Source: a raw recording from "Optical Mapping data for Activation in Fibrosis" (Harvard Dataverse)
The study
Voltage-dye optical mapping of paced atria from 7 animals (3 control, 4 with a history of persistent atrial fibrillation, AF), each paced from four sites, to record electrical activation.

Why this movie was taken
It is one recording of that set: the epicardial left atrial roof of an isolated, perfused goat heart, animal G19013, after at least 6 months of induced persistent AF (any arrhythmia was shocked away before pacing). Dye di-4-ANEPPS; blebbistatin suppresses contraction. Pacing is from the 'right' electrode (pulmonary-vein side; may not match the screen side): S1 train every 500-600 ms, then one premature S2. Stimulus instants are not given; analysis windows from movie start are 40-120 ms (last S1 beat) and 340-460 ms (S2 beat; listed coupling 200 ms, unverified). Left: raw fluorescence. Right: same field, -dF/F against the first 40 ms, black -0.3% to white 3.4%, brighter = depolarised, Gaussian-smoothed. Dim areas are noisy; drift and motion are uncorrected. Field 17 x 17 mm, 85 µm per movie pixel. 500 frames, 1.98 ms each (6 camera frames averaged), an excerpt covering 3.130-4.120 s of 8 s. Fixed contrast.

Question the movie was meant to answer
Where and when does the mapped tissue depolarise and recover around the last regular beat and the premature stimulus, and how do the two compare?

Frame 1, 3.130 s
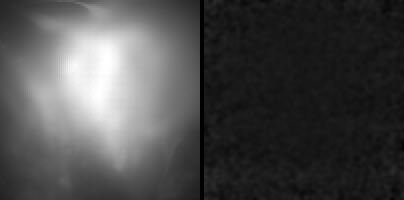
The tissue is the outer wall of a goat's left atrial roof, a sheet of atrial myocytes joined by gap junctions. Normally, current from an excited cell brings its neighbours to threshold; sodium channels open, the upstroke takes a few milliseconds, and the wave travels on. Calcium current then sustains depolarisation until potassium currents repolarise the cell, and sodium channels must recover before it can fire again. Di-4-ANEPPS in the membranes dims on depolarisation, hence the inverted signal, while blebbistatin uncouples excitation from contraction.

After at least six months of AF, this atrium has probably remodelled: in other work, AF shortens atrial action potentials and refractoriness, and fibrosis can separate muscle bundles. The experiment compares a regular S1 beat, meeting well-recovered tissue, with a premature S2 that may meet partly refractory tissue and conduct slowly or unevenly.

The myocytes are probably in diastole, between beats: the map is flat apart from fine noise, with no wavefront in the whole field or close-up. Because this frame belongs to its own 40 ms baseline, near-zero signal alone cannot prove rest. Uneven raw fluorescence mainly reflects dye, illumination and surface shape; the dim margins will report voltage less reliably.

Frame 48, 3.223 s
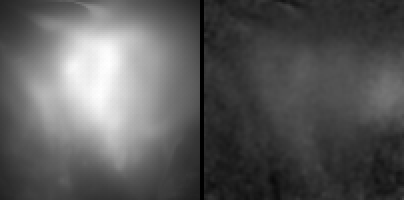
The atrial roof is now depolarising, most likely as the last regular S1 beat, since the timing falls in its analysis window. The signal stayed flat until about 3.178 s, beyond the baseline period, which strengthens the earlier reading of diastole. Myocytes at one lateral margin then depolarised first, from about 3.180 s. By 3.195 s their patch had reached a weak step, and it then rose more slowly while staying only a few millimetres wide. The central roof began to rise only near 3.215 s, and by 3.223 s a weaker signal covered most of it.

This wait of about 35 ms followed by fast spread could mean that the wave left its entry region with difficulty, then recruited well-coupled bundles. Alternatively, excitation may have reached the centre through deeper muscle. The frames cannot separate these, nor show whether the electrode lies near that margin. The early patch is still brightening after more than 40 ms, far longer than a single-cell upstroke, probably because each recorded point averages cells firing at different times and depths. The dim periphery shows little clear signal; streaks at one edge suggest slight motion.

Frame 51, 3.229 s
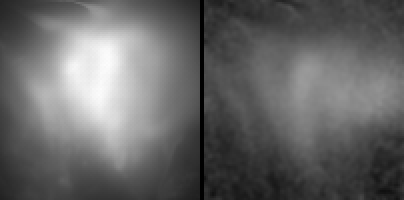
The central roof is now in its upstroke as sodium current depolarises more of its myocytes. In 6 ms the central signal roughly doubles and catches up with the early lateral patch, which rises less, so the two merge into one depolarised region.

The centre brightens almost in place, with no sharp front sweeping in from the margin. A narrow band several millimetres long begins to stand out by 3.225 s and stays stronger than some of the tissue between it and the patch. That order weakens a purely step-by-step surface spread. The band is probably a well-coupled muscle bundle, or a place where a wave from deeper muscle reaches the epicardium. However, it lies along the brightest raw fluorescence, so better dye signal or thicker muscle there could also make it prominent.

Tissue beyond the band rises more weakly, while the dim lower corner beside the early patch stays dark and noisy. Delayed activation there cannot be told from poor signal.

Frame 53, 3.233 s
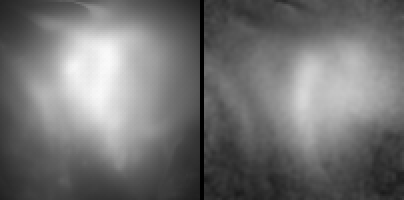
The sodium-driven upstroke is still gathering across the central roof: over 4 ms the depolarised signal climbs steeply in both the band and the tissue between it and the early lateral patch. The band stays strongest and lengthens toward the lower roof, while myocytes at the upper end of the intervening tissue, weak at 3.229 s, nearly catch up. The early patch gains less, as expected if most of its cells have already fired.

Beyond the band the signal rises too, but its level now is only about what the centre had shown a few milliseconds earlier. That tissue has raw fluorescence as bright as the band's, and the map is divided by resting fluorescence, so dye brightness alone, which I suggested earlier, explains the band poorly. The step could reflect delayed conduction across bundles or fewer cells firing together; later timing should help decide. A faint streak farther out follows a raw-fluorescence feature, so it may be another bundle or motion. The lower corner remains unreadable.

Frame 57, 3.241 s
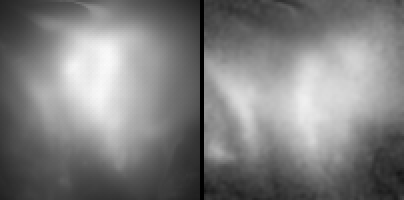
The depolarisation is now reaching the far side of the atrial roof, while the tissue excited first nears its peak. Over 8 ms the central band and early lateral side gain signal mainly up to about 3.237 s, then level off, as expected once most of their myocytes have fired. Tissue just beyond the band began rising with it and passed half its rise only 1-3 ms later, but it keeps climbing. So the edge there is a slower, more staggered upstroke rather than a wave arriving late as a whole: some of its cells or depths fire with the band, others several milliseconds after. The outer streak rises fastest in the last few milliseconds, joined by a small patch near the far lower margin.

The streak lies 5-6 mm from the band and lags it by very roughly 8 ms, a reasonable atrial conduction speed if the wave travels along the surface. Yet it stands out before the gap has filled, so it may be a separate bundle or be fed from deeper muscle. Because its sharp edge follows a raw-fluorescence feature, motion may exaggerate it. The dark lower corner beside the early patch remains unreadable.

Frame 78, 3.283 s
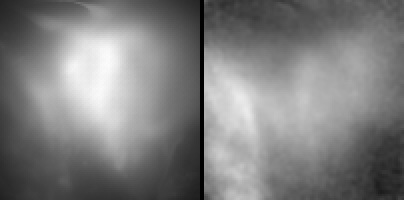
The last regular beat finishes activating the far side of the roof, and the tissue then begins to repolarise. At 3.241 s myocytes just outside the streak were already a little over halfway through their upstroke; by 3.249 s most had depolarised, and the far lower margin followed by about 3.255 s. The streak's sharp outer edge softened greatly as that tissue fired, so it was probably mainly a small step in activation time, only 3-4 ms, more than motion. The small far patch lit before its surroundings, suggesting a second route, perhaps through deeper muscle.

From about 3.249 s the central band and early side fade steadily without a flat plateau, while the far region fades later and stays strongest. Recovery thus starts roughly in activation order. A sloping decline fits potassium currents soon outweighing calcium current, but it is no sign of remodelling, because control atria recorded in the same way also slope down without a plateau; optical averaging adds to it. The streak's persisting inner edge, which follows the raw feature, may still reflect motion or local dye response. Recovery is incomplete at 3.283 s.

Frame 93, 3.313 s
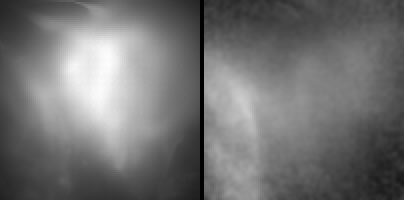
The atrial roof keeps repolarising, probably as outward potassium currents outweigh the waning inward calcium current. The central and early-side signal falls smoothly over these 30 ms, with no sharp recovery front, and no new upstroke appears. About 80 ms after the central upstroke, its signal is still just over half its peak, so many myocytes are probably still partly depolarised and their sodium channels not fully recovered.

The central band fades until it barely stands out from its neighbours. Probably gap junctions are evening out voltage as the cells recover, although optical averaging could also blur small differences. The far region still holds about 70-75% of its own peak. It fired only some 8-18 ms after the centre, but its fall lags by more than that, so late activation alone does not explain it; its action potentials are probably longer, or its optical signal relaxes more slowly. The streak's inner edge fades along with that region, which suits a local difference in voltage or dye response better than a fixed displacement, though slow motion is not excluded.

Uneven recovery could matter for S2: a premature beat arriving too soon would meet the far side less recovered than the centre.

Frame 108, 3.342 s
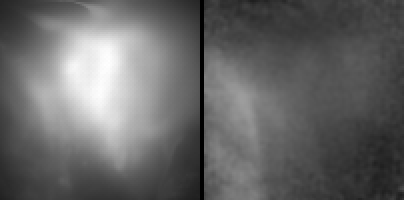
The atrial roof is in late repolarisation after the S1 beat. Over these 29 ms the signal falls smoothly almost everywhere, with no new upstroke and no travelling recovery edge, probably because potassium efflux is returning the myocytes toward rest as the inward calcium current closes.

The central band no longer stands out, so the central roof now recovers as one region. The early lateral side becomes slightly darker than the tissue next to the streak, but relative to its own peak it is no further recovered than the centre although it depolarised first. Both are down to about a third of peak, while the far region still holds more than half, so the two-part pattern of recovery no longer copies the activation sequence step by step.

About 110 ms after the central upstroke, a residual signal remains. It could be the slow tail of repolarisation, averaging over cells at different stages, or uncorrected drift, so it does not measure sodium-channel recovery. The far side lags even relative to its own peak, so a taller peak alone does not explain it, although the signal is not calibrated to voltage. The streak's inner edge fades in place, which again argues against fixed displacement as its main cause.

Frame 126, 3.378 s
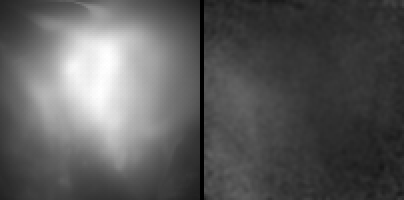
The atrial roof is nearing the end of its S1 repolarisation, as its myocytes probably settle toward the resting potential under inward-rectifier potassium current. The signal keeps falling smoothly across the roof, without a new upstroke. The central and early lateral roof is now almost uniform and only a little above baseline, about 150 ms after the central upstroke. The far region falls further over these 36 ms but still holds about a third of its peak, twice the fraction left in the centre. The absolute difference is closing, but it outlasts the small delay in activation, which suits longer action potentials there or a slower optical tail.

The streak's inner edge stays in place, softens and is much fainter by 3.378 s, although its raw-fluorescence feature persists. An edge that shrinks with the action potential suits a local difference in voltage or dye response, although motion that slowly relaxes could look similar.

The small residual may be the last of repolarisation or drift. S2 will probably meet more evenly repolarised tissue than at 3.313 s, but sodium-channel recovery can lag behind voltage, especially after AF remodelling, and this signal cannot show it.

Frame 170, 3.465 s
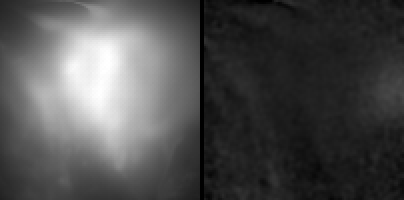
Most of the atrial roof completes its S1 repolarisation, while myocytes at the early lateral margin begin to depolarise again. The centre settles near baseline and the far region's excess is essentially gone by about 3.436 s, so much of the earlier residual was probably late repolarisation. The faint lines now emerging there follow raw-fluorescence features and suggest slight motion, not activation.

The new patch, a few millimetres wide, is just visible at 3.408 s, levels off by about 3.43 s, and is still weak and confined at 3.465 s. It appears roughly 225 ms after the S1 patch in the same region, so it is probably the S2 response. Its height is close to the step at which the S1 patch also paused before the roof fired, and its return to this site supports a paced entry there.

After S1, the signal began to spread through the central roof within about 35 ms; this patch has not visibly spread in nearly 60 ms. Incompletely recovered sodium channels, or fibrosis giving the entry site too little current to excite its neighbours, could explain this. It may instead be passive spread from unseen or deeper tissue.

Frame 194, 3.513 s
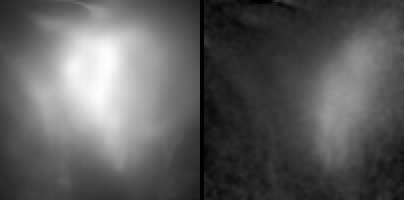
The premature beat is now propagating: after lingering at the lateral margin, depolarisation recruits a long strip of myocytes a few millimetres inside that margin and advances toward the central roof. The weak signal first creeps inward only about 2 mm between 3.465 and 3.497 s, where a stronger focus appears. By 3.505 s the focus has become a strip roughly 9 mm long, and by 3.513 s its central side has moved inward by about another 2 mm, near 0.25 m/s.

Fast lengthening with slower sideways advance suits anisotropic conduction, with current passing more easily along fibres than across them, although a breakthrough from deeper muscle could also light a strip almost at once. The spread shows that the wave is now actively conducted, but it does not settle whether the earlier patch was local capture or passive signal from unseen tissue.

The delay from first patch to wider recruitment is about 90 ms, against roughly 35 ms after S1. Incomplete sodium-channel recovery or weak current supply through fibrotic tissue could slow the entry. The far side shows no clear upstroke yet.

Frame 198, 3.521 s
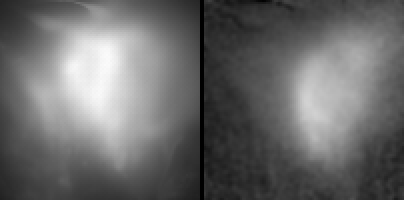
The premature wave crosses into the central roof and recruits the myocytes along the brightest raw fluorescence, apparently the band seen after S1. Its inner edge advances about 3 mm in 8 ms, roughly 0.4 m/s and faster than just before, as expected if sodium channels are better recovered here or the wave is better supplied with current.

Most of that advance happens by 3.517 s. The edge then slows while the tissue behind it brightens and the boundary sharpens. During S1 the upstroke also became slower and more staggered beyond this band, so the wave may be pausing where bundles are poorly coupled, although 4 ms is too short to establish block.

A small focus brightens from 3.513 s on the wave's inner border before merging into the band, possibly a local breakthrough from deeper muscle. Unlike S1, when the whole central roof fired within about 4 ms, S2 sweeps through the intervening tissue first and reaches the band some 10-15 ms after the strip. The far side rises only faintly, probably early activation, electrotonic current or scattered light.

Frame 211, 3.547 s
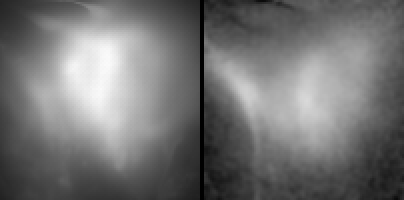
The premature wave gets past the central band and reaches the bundle at the streak, so the halt I suspected was delay, not lasting block. Between 3.525 and 3.543 s the depolarised signal extends outward and fills much of the gap, although its upper part stays weaker.

The streak appears faintly at 3.535 s, before the gap has filled, and is strong by 3.547 s. As in S1, it may be a separate bundle or be fed from deeper muscle. It lags the band by about 23 ms, against about 8 ms after S1, suggesting slower conduction, probably through incompletely recovered sodium channels.

Tissue outside its sharp outer edge has barely begun to rise. A step of only 3-4 ms at the same site after S1 has thus become a much longer pause, which suggests a fixed weak connection, perhaps fibrosis or a change in fibre direction. The thin lower extension follows a raw-fluorescence feature and may include motion.

Meanwhile the central band and early side hold near their peak until about 3.535-3.54 s and only then start to fade, just beginning to repolarise before the far side has fired.

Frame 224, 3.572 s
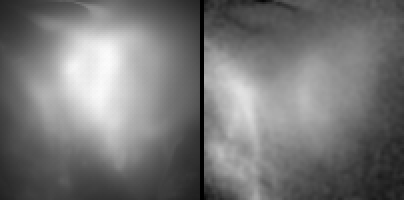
The premature wave leaves the streak and recruits the far side of the roof, while the central band and early side keep repolarising. From 3.547 to about 3.564 s the streak's outer edge creeps outward by only 1-2 mm, roughly 0.1 m/s. Near 3.559 s a separate patch appears by the far lower margin, then grows toward the streak, and by 3.572 s most tissue between them has depolarised.

A patch there also lit early after S1, which strengthens the idea of a second route, perhaps through deeper muscle. The late, rapid filling would suit two converging wavefronts, though cells activated from below could look similar. Fine lines within the patch may include motion.

After S1 this outer tissue filled within about 8 ms; here it takes about 25 ms. Incompletely recovered sodium channels would supply less current across a weakly coupled junction, so the same junction delays S2 more. The extreme lower corner remains dark.

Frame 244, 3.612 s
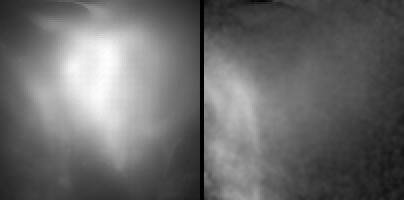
The S2 wave finishes activating the far side of the roof, and repolarisation then takes over. The last tissue, along the far lower margin, depolarises by about 3.58-3.59 s, so from first visible patch to last activation S2 needs about 180 ms, against roughly 75 ms after S1. About half of the extra time is the lingering entry; the rest is slower crossing of the roof.

From about 3.578 s the early lateral side and central band fade smoothly, probably as outward potassium currents outweigh inward calcium current. The lateral side darkens first, then the band, while tissue nearer the streak stays slightly stronger and the far region strongest, still above 80% of its peak when the centre is below half. Recovery again broadly follows activation, now with a larger time difference across the roof.

Late-firing tissue beside recovering tissue could in principle allow re-entry, but no new upstroke returns to the centre, perhaps because its sodium channels are still refractory. The streak's persistent inner edge follows a raw-fluorescence feature, so it may be local dye response or motion rather than a true recovery boundary.

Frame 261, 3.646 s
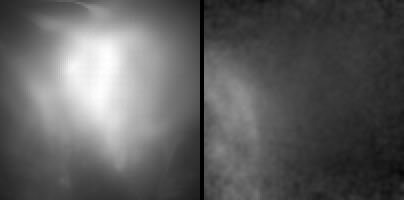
The atrial roof is now mostly repolarising after S2, and no new upstroke appears anywhere. Over these 34 ms the central band and early lateral side lose most of their remaining signal and merge into one nearly uniform, low region, about 125 ms after the central upstroke. Their potassium currents are probably carrying the myocytes close to rest.

The far region, which fired 40-70 ms later than the centre, fades in place and remains clearly stronger, so recovery still follows activation. The streak's inner edge dims and softens with it without moving, as after S1, which again suits a local difference in voltage or dye response better than fixed displacement.

A wave re-entering the centre becomes less likely: the centre has probably regained much of its excitability, but the far side is itself recovering and supplies no visible wavefront. The centre seems at least as low as at a similar delay after S1. Premature atrial action potentials are often shorter in other work, but drift prevents a firm comparison.

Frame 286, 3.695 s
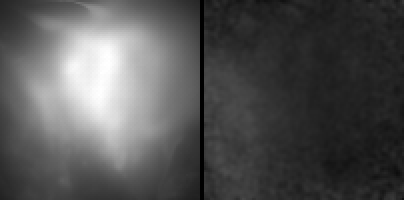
The far side of the roof now completes most of its S2 repolarisation, probably as inward-rectifier potassium current brings its myocytes back toward rest. Its signal falls smoothly and in place over these 49 ms to a little over a quarter of its peak. The centre, already low, settles close to baseline. The streak's inner edge softens without moving and is much fainter, as it was after S1.

At the streak, recovery takes about as long as after S1. Conduction delay may explain this: the interval between S1 and S2 activation was about 225 ms at the first patch, but nearly 290 ms at the central band and just over 300 ms at the streak. The beat thus became less premature as it travelled, giving distant cells more time to recover. Beyond the streak the interval was about 330 ms, yet that tissue recovers sooner than after S1, with 27% of its signal left about 130 ms after its upstroke against roughly 40%. Prematurity therefore does not explain its shortening. Its neighbours were already repolarising when it fired, so they may draw current out of it and hasten its recovery, although scattered light from them could mimic this.

No new upstroke appears as the last depolarised tissue fades, so re-entry within the mapped area now looks unlikely.

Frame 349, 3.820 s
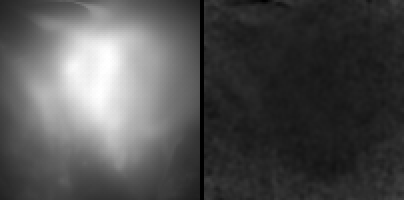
The atrial roof finishes recovering from the premature beat and then goes quiet, its myocytes probably held near resting potential by inward-rectifier potassium current. The far side's last excess shrinks markedly by 3.717 s and is essentially gone by about 3.737-3.757 s. The tissue beyond the streak lost four fifths of its signal about 135 ms after firing, against about 165 ms after S1, whereas the centre took about 135-145 ms after both beats. Because the last tissue to fire recovered faster, the far side reached this level about 50 ms after the centre in both beats, although S2 activation was far more spread out. Shortening of late-activated action potentials by already recovering neighbours is known from rat ventricle, though it was not significant in pig ventricle (PMC3792354); scattered light could add to the effect here.

From then to 3.820 s no new upstroke appears, even though most cells have probably regained excitability. Without a surviving wavefront, recovered tissue has nothing to re-excite it, so S2 slowed conduction but did not start visible re-entry here. Activity outside the field remains possible. The slight rise along the dim lower margin has no front and is probably drift; the faint lines on the far side suggest small motion.

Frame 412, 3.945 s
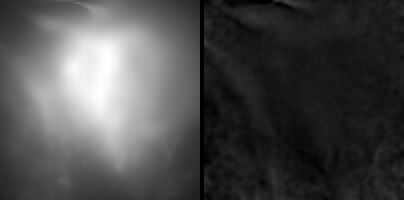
The atrial roof stays in diastole, its myocytes probably held near rest by inward-rectifier potassium current. No patch or front of depolarisation appears in these 125 ms, now about 430 ms after S2 reached the centre. Most cells should be excitable again, so the silence means that no effective stimulus, sinus beat or ectopic beat has visibly reached them. It also makes delayed re-entry from outside the field less likely.

The slight rise along the dim lower margin has faded by about 3.86 s without spreading, as expected of drift. Paired bright and dark lines strengthen slowly along raw-fluorescence features, including the streak, which suggests a small tissue shift. With the mapped atrium quiet, ventricular movement or perfusion pressure could be moving it. Motion alone can therefore outline the streak, but far more faintly than during either beat, so the activation steps there were probably mainly electrical.

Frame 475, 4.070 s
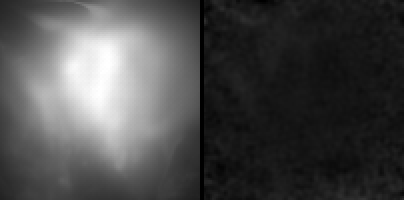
The atrial roof remains in diastole, its myocytes probably still held near rest, and no patch or front of depolarisation appears in these 125 ms. About 660 ms have now passed since the first S2 patch, longer than the 500-600 ms S1 interval, so no further regular beat has captured the mapped tissue. Pacing has probably paused after S2, with no sinus or ectopic beat reaching this region.

The paired lines along the streak and other raw-fluorescence features weaken from about 3.987 s and are mostly gone by 4.029-4.051 s. A slow change that reverses without spreading suits tissue shifting and then relaxing back, perhaps with ventricular movement, rather than electrical activity.

The central roof ends close to the level of the opening baseline almost a second earlier. This supports that baseline as diastolic and suggests little net drift there, so the late residuals after each beat were more likely slow repolarisation, although transient motion could still have contributed.

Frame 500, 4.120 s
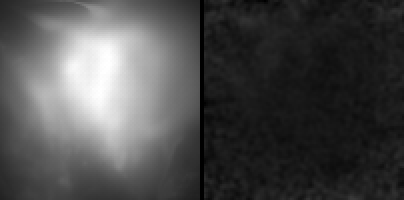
The atrial roof stays in diastole to the end of the recording, its myocytes probably still held near rest by inward-rectifier potassium current. Over these 50 ms the map shows only fine noise, strongest in the dim margins, with no patch or front of depolarisation. About 710 ms have now passed since the first S2 patch without another visible beat, which further supports a pacing pause and a premature beat that ended without visible re-entry here.

Taken together, both beats lit the same lateral margin first and reached the far side last, but they crossed the centre differently: after S1 the central roof fired almost at once, whereas S2 swept from a strip to the band. At the streak's outer edge, a step of a few milliseconds after S1 became a pause of about 20 ms or more after S2. Between the main upstrokes of centre and far side, activation spread over about 20 ms after S1 and 70 ms after S2. The centre recovered about as fast in both beats, while the far side recovered faster after S2. The slowing suits incompletely recovered sodium channels at fixed weak connections. Fibrosis could provide those connections, but this voltage signal cannot show it, and one recording cannot attribute the delay to AF.

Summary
The left atrial roof is a sheet of gap-junction-coupled myocytes, in which each depolarising cell supplies current to the next. After diastole (3.130 s), the last regular beat, S1, appeared at one lateral margin at about 3.180 s. After a wait of about 35 ms the central roof fired almost at once (3.223-3.233 s), and the far side followed by about 3.255 s. Repolarisation broadly ran from centre to far side (3.283 s) and was essentially complete by 3.436 s.

A weak patch, probably the S2 response, appeared at the same margin at about 3.405 s. It lingered until a strip lit a few millimetres inside that margin at 3.497-3.513 s, then crossed the central band (3.521 s), the streak (3.535-3.547 s) and the far side (by about 3.59 s). The last excess signal faded by 3.737-3.757 s. Incompletely recovered sodium channels meeting weak connections probably slowed S2. No wave returned, and the roof stayed quiet to 4.120 s, probably held near rest by inward-rectifier potassium current.

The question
The movie answers this partly. Both beats lit the same margin first and the far side last, but S2 took about 180 ms to activate the field, against roughly 75 ms for S1 (3.180-3.255 and 3.405-3.585 s). Because the first S2 patch precedes the listed analysis window, it may be local or deeper activity; comparing only main upstrokes from centre to far side, S2 took about 70 ms and S1 about 20 ms. S1 recruited the centre within about 4 ms, whereas S2 swept across it in about 16 ms. The far side recovered last in both beats (3.283, 3.646 s). Four fifths of the signal was lost about 135-145 ms after the upstroke in the centre in both beats, but on the far side in about 165 ms after S1 and 135 ms after S2. The far side therefore reached that level about 50 ms after the centre in both beats. Stimulus times, dim corners, depth averaging, drift and motion prevent exact activation latency or action potential durations.

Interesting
1. The faint patch lingered about 90 ms before S2 spread, against about 35 ms after S1, and paused at a similar weak level in both beats. It could be local capture with too little current to excite its neighbours, or signal from deeper or unseen muscle. The delay is clear; its cause is uncertain. Stimulus timestamps, varied coupling intervals and simultaneous endocardial mapping would help.

2. Activation stepped at the streak's outer edge by only 3-4 ms after S1 but by about 20 ms or more after S2. A fixed weak junction that strains further when sodium current is reduced is moderately likely; motion may sharpen the edge. Pacing from the opposite side, motion correction and aligned histology for fibrosis, fibre direction and connexins would test it.

3. The far side recovered about 30 ms faster after S2 although it fired some 330 ms after its S1 upstroke. Current drawn by neighbours already repolarising could shorten its action potentials, but scattered light and unlike upstroke shapes limit confidence to moderate. Microelectrodes beyond the streak, and S2 pacing from the far side, would test it.

4. A far lower patch lit before its surroundings in both beats. A second route through deeper muscle is plausible, but confidence is low to moderate because the signal is noisy. Transmural electrodes or dual-surface mapping should show earlier activation beneath it.

